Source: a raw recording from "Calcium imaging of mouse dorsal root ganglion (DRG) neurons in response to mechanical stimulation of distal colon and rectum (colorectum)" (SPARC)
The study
The authors image DRGs still connected ex vivo to the distal colon and rectum, applying mechanical stimuli (distension, mucosal shear) and then chemical stimuli (acidic hypertonic solution, inflammatory soup), to characterise colorectal sensory neurons and where they lie among thoracolumbar and lumbosacral DRGs.

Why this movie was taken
One of many raw recordings, not chosen for what it shows and possibly uneventful. It shows the S1 DRG of mouse 20200624 (female, 18.2 weeks, saline group). The file name indicates mucosal shear, fluid flow along the colorectal lining; onset times are not recorded. VGLUT2 sensory neurons express GCaMP6f (brighter when calcium rises); only a small share of a ganglion's neurons serve the colon. Live, widefield. Top: fluorescence as deposited, reduced in size. Bottom: same field, aligned, each spot's rise over baseline relative to its surroundings (black none, white 4%), lightly smoothed in space and time; it hides whole-field changes, and focus shifts, movement or debris can light it up. Rings or crescents there when tissue shifts are probably dust. 175 frames, one in 12 of 2100 kept, 0 to about 35 s (timed from this mouse's other recordings); brief events can be missed. Scale unknown.

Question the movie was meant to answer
Do any neurons in this ganglion change calcium during the recording, and if so which, when and for how long?

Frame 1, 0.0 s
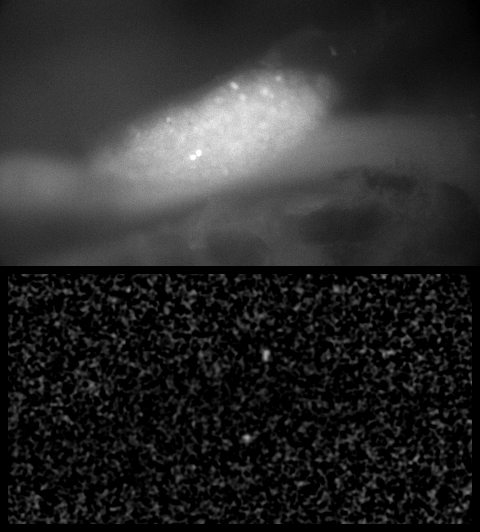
This is a mouse S1 dorsal root ganglion, an elongated mass of sensory neuron cell bodies continuous at both ends with paler bands that are probably its root and nerve. Each neuron sends one axon branch to a peripheral target and another to the spinal cord. Few serve the colorectum, and fewer still should fire when fluid shears its lining: in an earlier study with this kind of preparation only about a fifth of S1 colorectal afferents were shear-sensitive mucosal ones, the rest being muscular afferents that answer distension (PMC6513768). Spikes reaching the soma open voltage-gated calcium channels; GCaMP6f then brightens quickly and dims over roughly a second as calcium is cleared. The experiment asks which VGLUT2 neurons respond this way, though shear onset is unknown.

At the start the ganglion looks mostly quiet. Packed somata merge into a diffuse glow, with a few standing out: an adjacent, very bright pair toward the lower side and a looser group along the upper flank. The pair shows no rise over baseline, so its brightness probably reflects strong expression or persistently high calcium, perhaps from injury, rather than a new response.

Two small spots do exceed baseline: one lies on or just beside a bright soma in the upper-flank group, the other near the lower margin without an obvious bright soma. These may be ongoing or spontaneous calcium elevations, but one frame cannot exclude a small focus shift.

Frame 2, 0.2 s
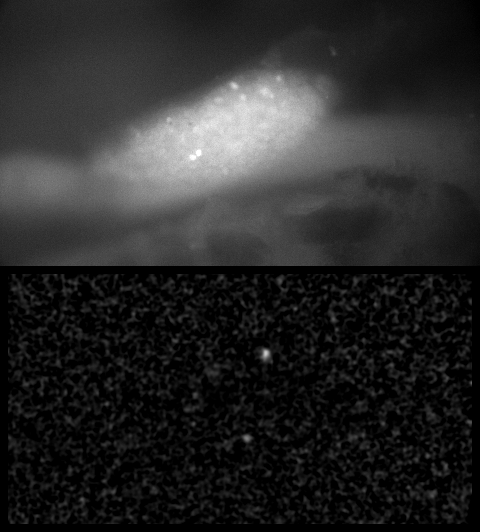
The upper-flank neuron is probably still holding raised calcium, and may be gaining a little: its spot over baseline is brighter and rounder than 0.2 s ago and still sits on the same bright soma. A compact, soma-sized signal fits calcium entering during spikes, with GCaMP6f summing closely spaced ones. The rise is only a few percent, but glow from neurons above and below dilutes the change in widefield, so the true change in that cell may be larger.

The spot near the lower margin persists without growing, so the two sites are not rising together. That argues weakly against one focus shift lighting both, although smoothing in time makes neighbouring frames partly share data.

The very bright pair and the rest of the ganglion show no clear rise. Because both signals were present from the first frame, their onset was missed, and nothing yet links them to shear rather than to spontaneous firing.

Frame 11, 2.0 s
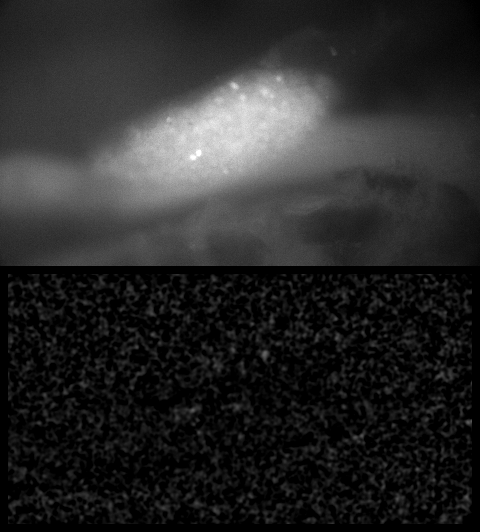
The upper-flank neuron is now clearing its calcium. Its signal stays near its earlier level until about 0.8 s, then falls steadily to a weak remnant at 2.0 s, at the same place. That course fits spiking that slowed or stopped, letting membrane pumps, the ER and mitochondria remove calcium faster than it enters. The decline probably combines tapering firing, calcium removal and the slower unbinding of calcium from GCaMP6f.

The cell at the lower margin follows its own course. It weakens to about half by 0.6 s, brightens again at 1.0 s, then merges with the background by about 1.4 to 1.6 s. The second rise is probably one or a few new spikes, so this cell was still firing after the recording began.

Two separate time courses make a shared focus shift unlikely as the main cause. Several other bright upper-flank somata do sit about 1% above their baselines together, so a small focus offset probably adds to the upper-flank neuron's signal, which is about three times larger. Bleaching is a poor explanation, since the very bright pair shows no comparable decline. No other neuron shows a convincing independent rise, and nothing ties either elevation to shear.

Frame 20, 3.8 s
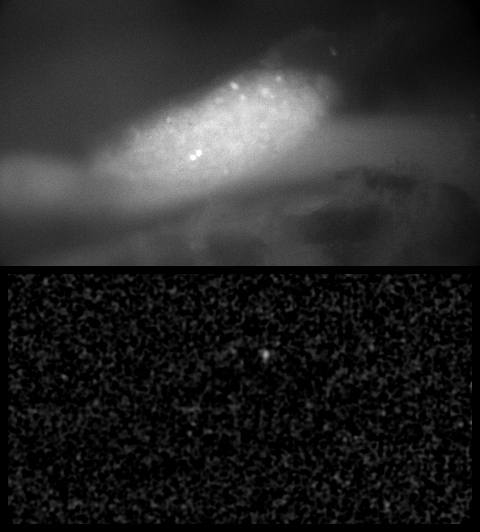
The upper-flank neuron is loading calcium again before it has fully cleared its first load. Its signal falls to about a third of its early level by 2.4 s, recovers by 3.0 s, wavers, and reaches its strongest level of this interval at 3.8 s, still as a compact spot in the same place. Renewed spiking probably reopens voltage-gated calcium channels faster than the cell can clear calcium. The climb over about a second fits several spikes summing better than one spike, although smoothing in time also blunts a sharp onset. The cell is therefore intermittently active, with a trough rather than a return to rest between its two elevations.

The lower-margin cell stays silent, and the rest of the ganglion shows no sustained rise. Faint arcs mid-ganglion are probably dust on the optics revealed by slight tissue movement, not neurons. Other bright upper-flank somata still sit about 1% high, so movement or focus may contribute to this cell's signal, but its trough and recovery are its own. Without a shear time, spontaneous bursting and a response to flow remain equally open.

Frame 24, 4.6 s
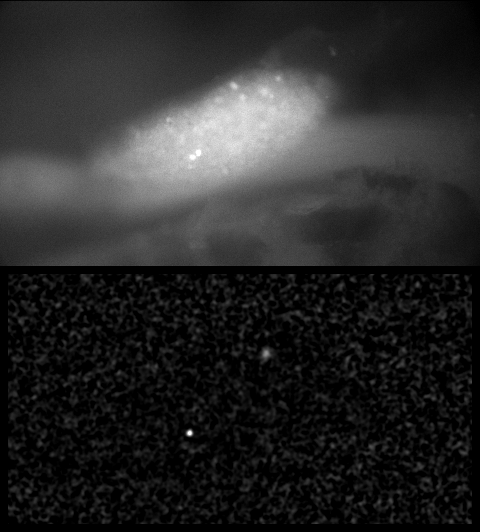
A second neuron has just fired: a compact signal, slightly smaller than one soma of the very bright pair, appears beside that pair on the side toward the lower margin. Its calcium climbs between 3.8 and 4.2 s, when its soma stands about 12% above its resting level in the raw image, and has fallen by about a third by 4.6 s. A rise over some 0.4 s fits a few spikes opening voltage-gated calcium channels in quick succession, with calcium then outlasting them. In a similar ganglion preparation, GCaMP6f followed single spikes at up to 4 Hz (PMC6513768), so a handful would be enough.

The soma is visible as a faint dot in the raw image and the pair shows no matching crescent, so tissue movement is unlikely. This is not the lower-margin cell seen at the start, which lies many soma widths away toward the broader end.

The upper-flank neuron holds a steady, moderate elevation, probably from continued firing. Its climb began over a second earlier, so the two cells are not simply synchronised. Nearly all other neurons stay quiet, which would suit a sparse colorectal population but does not show that shear drove either cell.

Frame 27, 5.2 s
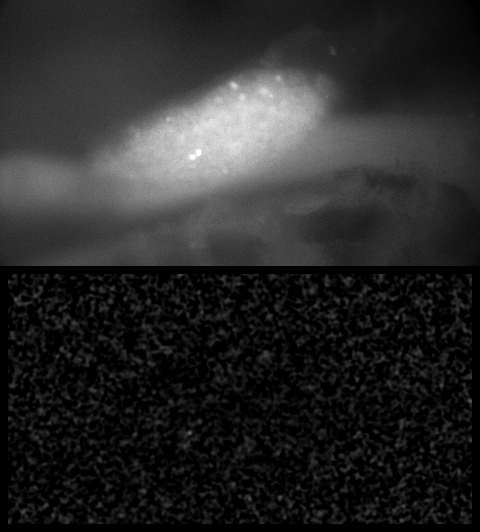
Both active neurons are now clearing calcium, so spiking has probably slowed or stopped in each. The cell beside the very bright pair falls quickly: its signal shrinks and dims by 4.8 s, is weak at 5.0 s and only modestly exceeds the flicker at 5.2 s. The fall is close to exponential with a time constant of about half a second, and with its onset near 4.0 s the whole event lasts little more than a second. That fits a brief burst followed by calcium removal and GCaMP6f's own decay, rather than sustained firing.

The upper-flank neuron drops almost as fast once it starts, losing more than half its signal between 4.8 and 5.2 s. Its second rise, from about 2.6 s, was held for over two seconds, which suggests a longer spike train that then ended rather abruptly.

Their declines overlap although their onsets differed by over a second. A shared drive that ended is possible, but two independent events would look the same. The pair stays unchanged and no other neuron joins in, so a shift in focus remains an unlikely main cause.

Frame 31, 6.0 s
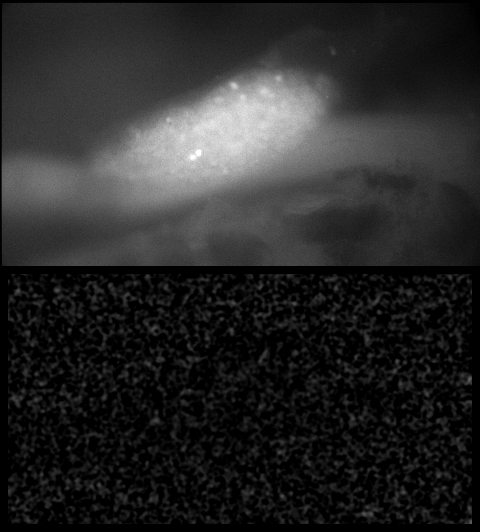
Both neurons that fired have returned to near baseline, and neither refires in this interval. The cell beside the very bright pair loses its last trace by about 5.4 s, so its soma cleared the calcium within roughly 1.5 s of the abrupt onset. That supports a brief spike or burst rather than continued firing.

The upper-flank neuron keeps a faint, uneven trace that thins to a sliver by 6.0 s. A little residual calcium or sparse firing could sustain it, but the ganglion seems to shift slightly near the end, and that could draw the same sliver at a bright soma's edge.

One weak patch, between the pair and the ganglion's nearer tapered end, appears at about 5.4 s and holds its place to 6.0 s. It could be a small calcium rise in a deeper, blurred neuron. It barely exceeds the flicker, and time smoothing helps it persist, so it is only a candidate.

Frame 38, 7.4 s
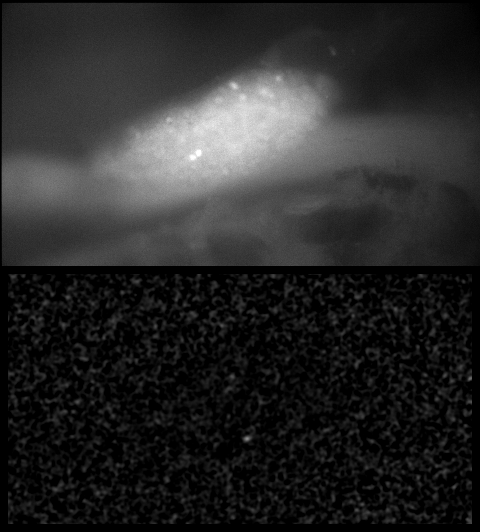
The neuron at the ganglion's lower margin, between the very bright pair and the broader end, is firing again. A weak rise at 6.2 to 6.6 s, just above the flicker, is followed by a stronger one that begins near 7.2 s and is a compact spot by 7.4 s, though still below the top of the scale. Such quick local rises fit one or a few spikes letting calcium into the soma. No bright soma stands out there, so the cell may express little GCaMP6f or lie deeper. It sits at the same place as the lower-margin spot seen at the start, so it is almost certainly the same neuron, silent since about 1.6 s apart from possible weak activity near 5.4 s. The pair does not light up with it, arguing against movement.

The upper-flank neuron and the cell beside the pair stay near baseline. The candidate patch toward the tapered end has faded; it was broad and weak enough to be a deep, blurred neuron or a small focus change. A faint spot mid-ganglion at 7.4 s is too weak to call.

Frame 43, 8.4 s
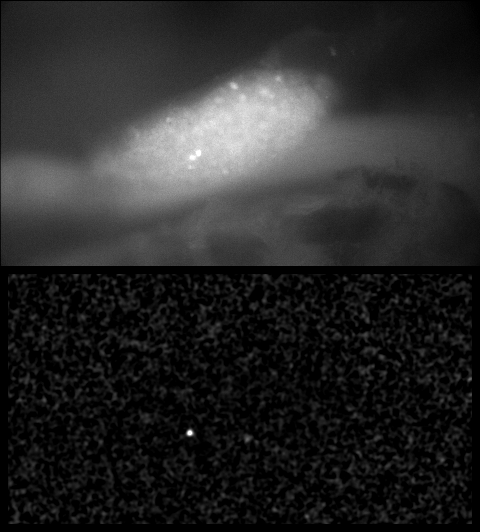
The neuron beside the very bright pair fires again, in at least two steps. Its signal appears at 7.6 s, holds through about 8.0 s, then jumps to its strongest at 8.4 s, when a distinct dot stands in the raw image about 10% above the cell's resting level. The first step matches a short burst or even a single spike, and the second arrives before its calcium is cleared, so the two sum. Repeated spiking, rather than one slow entry of calcium, therefore explains the climb of nearly a second.

The lower-margin neuron produces a smaller transient: it peaks at 8.0 s and has lost about a third of its signal by 8.4 s, fitting a short burst followed by clearance. One cell falls while the other rises, and the pair stays flat, so movement or focus shift is unlikely. The two sites are active at once and well apart, which confirms two separate neurons. The faint mid-ganglion spot has gone.

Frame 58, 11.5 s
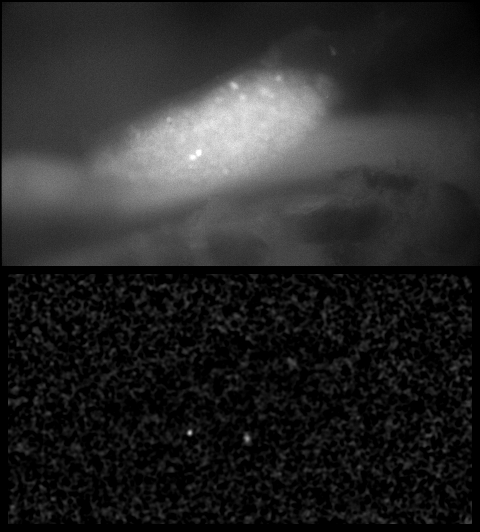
The neuron beside the very bright pair has moved to repeated firing at about one event per second, and the lower-margin neuron is active too. The first cell decays to a low near 9.3 s, rises strongly to a peak at 9.9 s, falls to a trough at about 10.5 s, peaks again at 10.9 to 11.1 s and is falling at 11.5 s. Each rise takes about 0.2 to 0.4 s and each fall follows the same half-second course, so separate spikes or very short bursts, each followed by fast calcium removal, are likely.

The lower-margin neuron brightens at 8.6 to 8.9 s, falls to baseline by about 9.9 s, climbs again by 10.3 s and stays raised to 11.5 s. This longer hump fits spikes summing, and its persistence as the other cell falls argues against movement.

The two cells do not pause together: the lower-margin neuron is at its quietest at 9.9 s, just as the other peaks. That gives no support to a common pulsing drive. The upper-flank neuron stays silent; a faint patch toward the broader end at 11.5 s is only a candidate.

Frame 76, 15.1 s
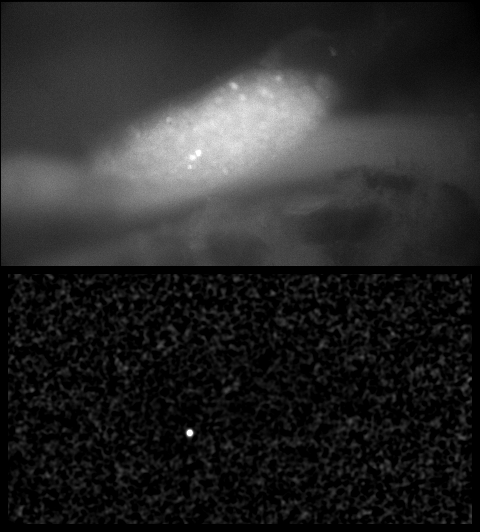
The neuron beside the very bright pair gives its strongest activity so far. It clears its calcium by 12.1 s and stays quiet until about 13.1 s, rises at 13.3 to 13.5 s, then jumps to a peak near 14.1 to 14.3 s. The processed signal sits at the top of its scale from there to 15.1 s, but the raw image shows that this is not a true plateau: the soma reaches about 18% above rest, falls to about 11% by 14.7 s and rises again to about 15% at 15.1 s. Successive bursts arriving before clearance is complete, the second of them the largest, explain this better than one sustained depolarisation.

The lower-margin neuron reaches its own highest level so far at 12.9 s, while the other cell is silent. It falls to near the flicker by 13.9 to 14.1 s, gives a second clear rise at 14.5 s, and is gone by 15.1 s. That second rise overlaps the other cell's peak, so the two neither alternate nor fire in step, which suits independent timing. The upper-flank neuron remains silent. Without a shear time, the stronger firing cannot be assigned to flow.

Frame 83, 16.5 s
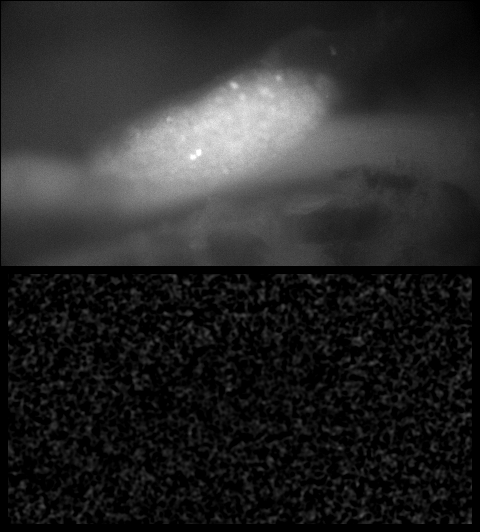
The neuron beside the very bright pair has stopped firing, or nearly so, and clears its calcium load. Its signal shrinks steadily from 15.1 s, drops below the scale's ceiling by about 15.9 s, leaves a trace at 16.3 s and is lost in the flicker at 16.5 s, when its soma no longer stands out in the raw image either. The smooth fall, without a rebound, fits pumps and internal stores removing calcium with little new entry, plus GCaMP6f's own decay.

The whole elevation lasted about three seconds, yet it decays with the same half-second time constant as the brief event near 4 s. In other sensory neurons, heavy loads can leave a slow tail as mitochondria release stored calcium; none shows here, so the few summed bursts probably left only a modest load.

The lower-margin neuron does not become active as this one falls silent, and the upper-flank neuron also stays quiet. Flow ending, adaptation or a spontaneous pause could each explain the silence.

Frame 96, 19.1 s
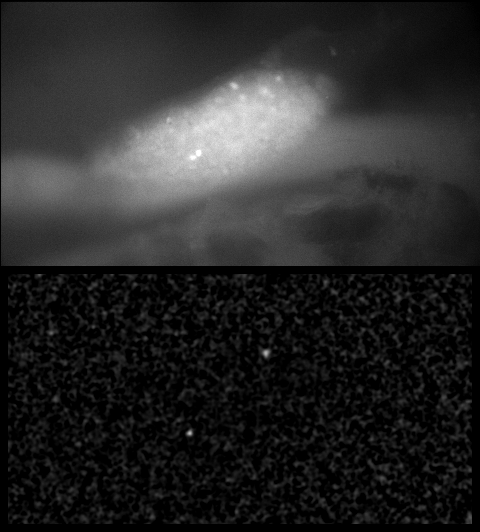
After a pause, three sites in the ganglion become active within little more than half a second. At about 18.1 s a signal in the upper-flank group begins to rise clearly, and it strengthens through 19.1 s. It is probably the cell last active near 5 to 6 s, ending a silence of some 12 s. This climb fits repeated spikes summing calcium in the soma.

The lower-margin neuron gives a weak rise at 17.3 s, then a stronger one from 18.1 s that peaks at 18.3 s and is gone by about 18.9 s, suggesting only a few spikes each time. By 18.7 s the neuron beside the very bright pair has fired again: its signal appears within about 0.2 s and is already declining at 19.1 s, with a rise about a third of its largest earlier one, so a single spike or short burst would suffice.

Their clustering revives the idea of shared drive, such as renewed flow, but staggered timing and different durations leave chance overlap possible. The pair stays unchanged, arguing against movement.

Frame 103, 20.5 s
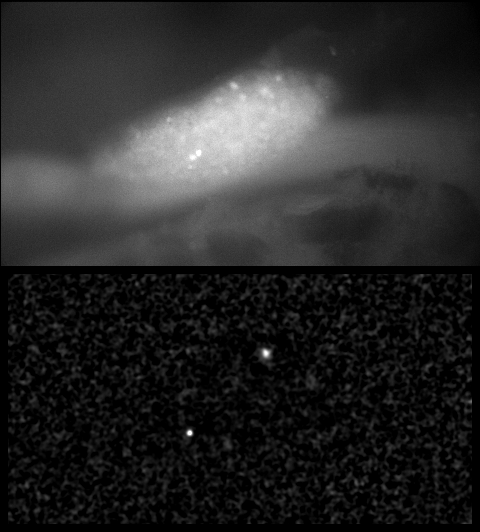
Two neurons are now firing together more strongly. The upper-flank neuron keeps climbing from 19.1 s and approaches the top of the scale by 20.5 s, more than two seconds after its rise began. That fits continued spiking. The signal centres just beside the brightest soma there, with a dim skirt over that soma, so the active cell may be a dimmer, partly overlapping neighbour.

The neuron beside the very bright pair declines to 19.5 s without fully clearing, then jumps by 19.7 s, decays, and jumps again at 20.5 s, when its soma stands out in the raw image. Two rises within about 0.2 s, 0.8 s apart, suggest separate spikes or short bursts adding to calcium left from the one before.

The lower-margin neuron joins briefly, with a small rise at 19.5 to 20.1 s. A broad, faint patch toward the ganglion's broader end emerges by 19.7 s, is clearest at about 20.1 s and fades by 20.5 s. It is only about a 1% rise, probably a deeper, blurred neuron, but remains a candidate. The overlap makes shared drive more plausible without tying it to shear.

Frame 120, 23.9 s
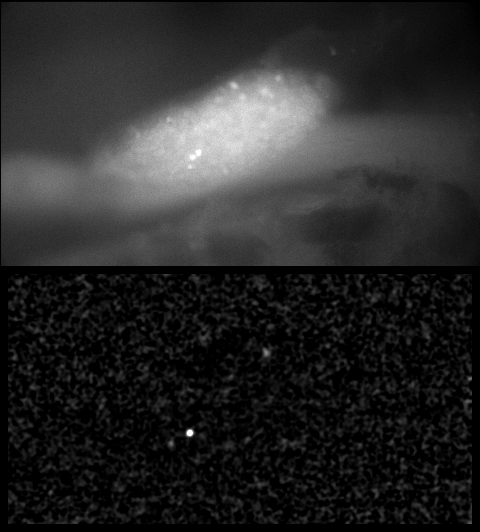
The neuron beside the very bright pair is in its longest active spell so far, a train of closely spaced calcium transients. Its calcium has not returned to baseline since about 18.7 s. Within this interval it peaks near 20.7, 21.5 to 21.7, 22.9 and 23.9 s, with troughs near 21.1 to 21.3, 22.5 and 23.5 s; the last peak is the largest, about 14% above rest, with the soma distinct in the raw image. A rhythm of about one event per second without full clearance fits spikes or short bursts arriving before calcium removal is complete.

The upper-flank neuron is unloading slowly. It falls from its peak at about 20.5 s to two-thirds by 22.1 s, holds a shoulder until 23.3 s, and is at about half by 23.9 s, so its firing probably tapered. One cell falling as the other surges weakens a simple shared drive, though different adaptation could explain it.

The lower-margin neuron gives a brief, weak rise at 22.1 s. A broad, faint patch beside it, toward the pair, is clearest at about the same time and may be a deeper neuron. A small spot toward the tapered end appears at 23.7 to 23.9 s; it exceeds the flicker but needs confirmation.

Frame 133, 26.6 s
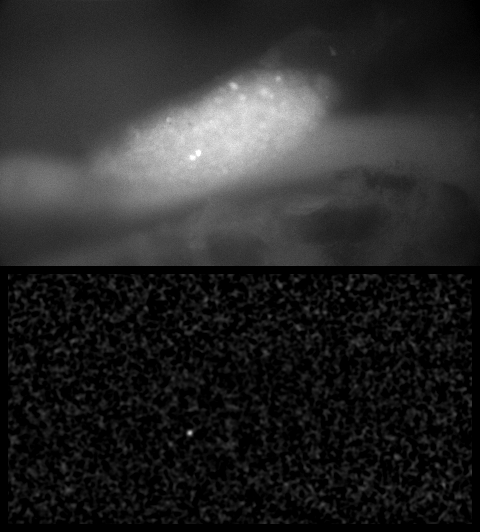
A fourth neuron has now fired, in the lower part of the ganglion between the very bright pair and the tapered end. Its trace weakens at 24.1 to 24.3 s, strengthens from 24.5 s, peaks at 25.7 s, then falls to about half by 26.1 s and is only a trace at 26.6 s. This compact, soma-sized rise over about a second fits a burst of summed spikes followed by rapid calcium removal.

The neuron beside the pair decays from 24.1 s to a low near 25.1 s, then fires another strong burst at 25.5 s, just before the fourth neuron peaks, and decays again by 26.4 s. It never quite clears, extending this spell to about eight seconds, but its events are now about 1.5 s apart rather than one, so its firing has probably slowed.

The upper-flank neuron brightens briefly at 24.7 s, then falls to a weak trace by about 26.1 s. The lower-margin neuron gives a clear small rise at 24.3 to 24.5 s. Two cells peaking within 0.2 s could share an input, but the fourth was silent through most of the other's earlier events, and the remaining peaks are staggered, which argues against movement and simple synchronous drive.

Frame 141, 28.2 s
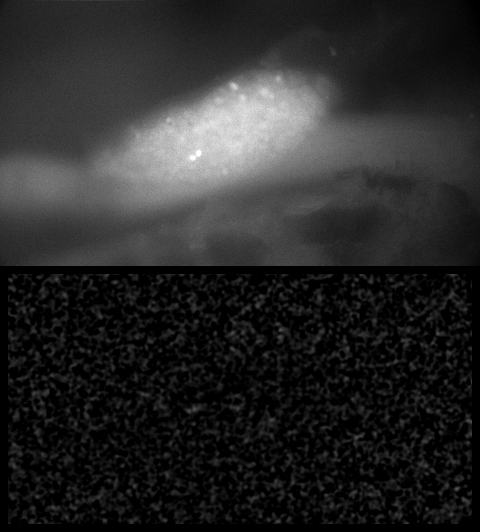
The neuron beside the very bright pair fires another burst, then clears its calcium, ending an elevation of about nine seconds that began near 18.7 s. Its small signal at 26.6 s jumps to the top of the scale by 26.8 s, shrinks from 27.2 s and is at the flicker by 28.0 s. A jump within about 0.2 s, of much the same size as its other steps, fits one or a few spikes adding calcium to an incompletely cleared soma. No slow tail follows, and the decay still has a time constant of half a second, so even this long train left a modest load.

The fourth neuron, toward the tapered end, fires again: its trace at 26.8 s is strong by 27.2 s, about 1.5 s after its last peak, and near the flicker by 28.0 s. This repeat at the same place confirms a real, intermittently active cell.

The two cells peak within about 0.4 s of each other for a second time and fall silent together, so shared drive stays possible without being shown. Faint arcs above the pair and mid-ganglion reappear together, probably dust on the optics revealed by slight tissue movement. The upper-flank neuron keeps only a weak trace, and the lower-margin neuron may give a very weak rise at 28.0 s.

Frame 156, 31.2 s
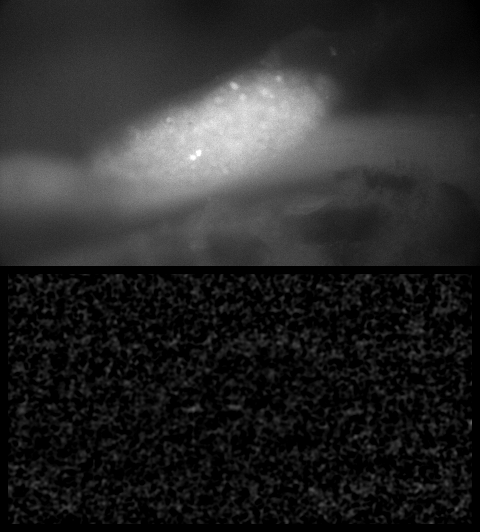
The neuron beside the very bright pair fires once more, briefly, before the ganglion grows quiet. Its signal is at the flicker at 28.6 s, rises by 28.8 s, peaks at 29.0 s at about 8% above rest and is gone by about 30.0 s. Place, size and half-second decay all match this cell's earlier events, so passing debris is unlikely; one or a few spikes would suffice.

Two weaker rises follow in other cells. The lower-margin neuron brightens at 29.8 to 30.4 s, and the fourth neuron at 30.2 to 30.8 s. Each is small but clearly above the flicker and at its own established place, so each probably reports one or a few spikes. The upper-flank neuron stays silent.

The faint streaks above the pair and mid-ganglion persist without developing like calcium transients; they are probably dust on the optics shown up by slight tissue movement. The lull at the end could follow reduced flow, adaptation or a spontaneous pause; similar gaps occurred earlier.

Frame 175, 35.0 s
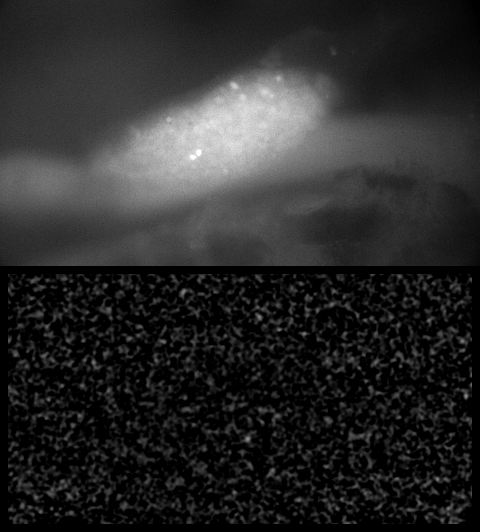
The ganglion stays nearly silent to the end, with only weak events in two cells. The neuron beside the very bright pair and the upper-flank neuron remain at baseline, so neither carries a lasting calcium load from its earlier firing. The lower-margin neuron gives a small rise at 31.8 to 32.8 s and weaker ones at 34.2 s onward, still present at 35.0 s, when flicker also grows, probably because smoothing has fewer frames to average. The fourth neuron gives a brief rise at 32.8 to 33.0 s that is gone by 33.4 s. Both the 32 s and 33 s events exceed the flicker about twofold and lie at established sites, so a few spikes in each cell are likely. The streaks above the pair and mid-ganglion hold their shape through 34.4 s, fitting dust shown up by slight displacement rather than calcium entry.

Over the recording, probably four neurons changed calcium, in transients of about a second up to one train of summed transients lasting about nine seconds. Their sparse, staggered activity suits a few colorectal afferents, but spontaneous firing is equally possible without a shear time.

